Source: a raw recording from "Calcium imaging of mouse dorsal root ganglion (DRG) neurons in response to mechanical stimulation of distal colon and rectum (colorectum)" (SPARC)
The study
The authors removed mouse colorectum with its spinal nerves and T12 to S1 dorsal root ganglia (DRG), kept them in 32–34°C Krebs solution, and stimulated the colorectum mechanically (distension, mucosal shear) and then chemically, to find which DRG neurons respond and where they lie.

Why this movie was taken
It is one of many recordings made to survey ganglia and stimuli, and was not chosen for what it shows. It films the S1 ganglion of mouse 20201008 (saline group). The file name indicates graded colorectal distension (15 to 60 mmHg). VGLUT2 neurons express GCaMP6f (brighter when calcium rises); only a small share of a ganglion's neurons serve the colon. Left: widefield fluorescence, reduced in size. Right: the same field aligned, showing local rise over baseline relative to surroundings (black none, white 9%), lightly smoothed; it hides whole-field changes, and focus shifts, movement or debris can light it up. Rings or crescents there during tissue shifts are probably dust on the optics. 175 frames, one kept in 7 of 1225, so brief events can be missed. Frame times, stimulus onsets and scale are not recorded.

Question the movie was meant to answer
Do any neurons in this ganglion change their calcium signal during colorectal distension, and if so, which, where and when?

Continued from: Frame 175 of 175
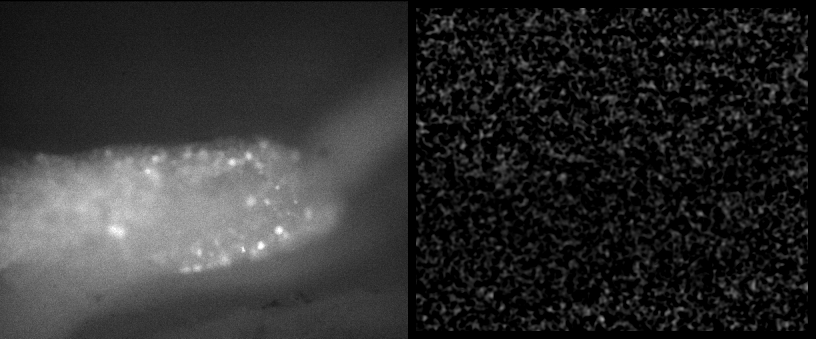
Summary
The S1 ganglion houses sensory neuron somata. When spikes from peripheral endings invade a soma, calcium enters and GCaMP6f brightens; pumps then restore rest. Most somata stayed quiet. The ganglion was displaced four times at even spacing (frames 8–31, 41–64, 74–97 and 106–130). The displacement grew each time, to about 1.6, 2 and 3 times the first. Another distension recording of this ganglion shows displaced periods at nearly the same frames, so a programmed stimulus, probably stepped distension, is the likely cause. If the recording lasted 30–35 s, each hold was 4–5 s, close to the 5-s steps at 15, 30, 45 and 60 mmHg used in a similar preparation [PMC6513768].

Two touching neurons beside a steady bright soma rose each time. The transient one peaked near 18, 46, 79 and 108 and fell while the tissue was still displaced. The sustained one held through 10–32, 43–66 and 75–98, then fell with each return; its fourth rise (107–130) is mixed with displacement. A neuron nearer the tapered end was silent in the first period, rose from 57, stayed raised until a dip to near baseline at 105, was strong again at 111–129 and reached rest by about 139. An opposite-flank cell was weakly raised at 60–68 and 74–102, with small rises near 120 and 131. In the wide end, the farther neuron fired weakly near 75, 95 and 112, strongly at 122–130 and weakly at 143. The neuron nearer the bright cluster rose from 125, peaked at 131–136 and was nearly gone by 150. Activity then stayed at rest.

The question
Yes for a few neurons, with the link to distension inferred. The strongest candidates are the pair beside the steady bright soma, because they followed all four displacements and had different time courses in the same still tissue, which movement cannot produce. Their pattern resembles low-threshold afferents, which respond to all four pressures. The neuron nearer the tapered end is convincing at 60–73, 93–104 and 111–135, because it changed in still tissue and outlasted the returns. Active from the second step on, it resembles a high-threshold afferent; both classes occur in S1 [PMC6513768]. The opposite-flank cell is probable but weak. The wide-end pair changed clearly, but without a consistent relation to displacement. Most other dim flank signals step with displacement and are probably movement, as in the other recording. Without pressure marks, colonic origin and thresholds remain unknown.

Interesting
1. Touching somata seem to code the same stimulus differently, one adapting and one sustained. The transient cell's peak also came sooner after each shift: about ten kept frames, then five, five and two. Higher pressure or sensitization could explain this. I am confident there are two cells, and moderately confident of the trend. Repeating one pressure, then randomizing pressures, with a calcium-insensitive reference fluorophore, would separate these.

2. The neuron nearer the tapered end began about 16 kept frames into the second displacement and kept raised calcium through the gap before the third. Slow recruitment through muscle contraction or released mediators, with afterdischarge or slow calcium clearance, could do this; a simple high threshold does not explain the delay. I am fairly sure of the timing, unsure of the cause. Test it with synchronized pressure traces, longer holds and blockers of contraction or purinergic signalling.

3. The nearer wide-end neuron began to rise before the last return and climbed most steeply during it, while the farther one fired in scattered bouts, one after the series ended. The first might be an off-response; the second looks intermittent or spontaneous. Confidence is low. Repeated 60 mmHg steps of varied duration, plus retrograde labelling from the colorectum, would test timing and target.

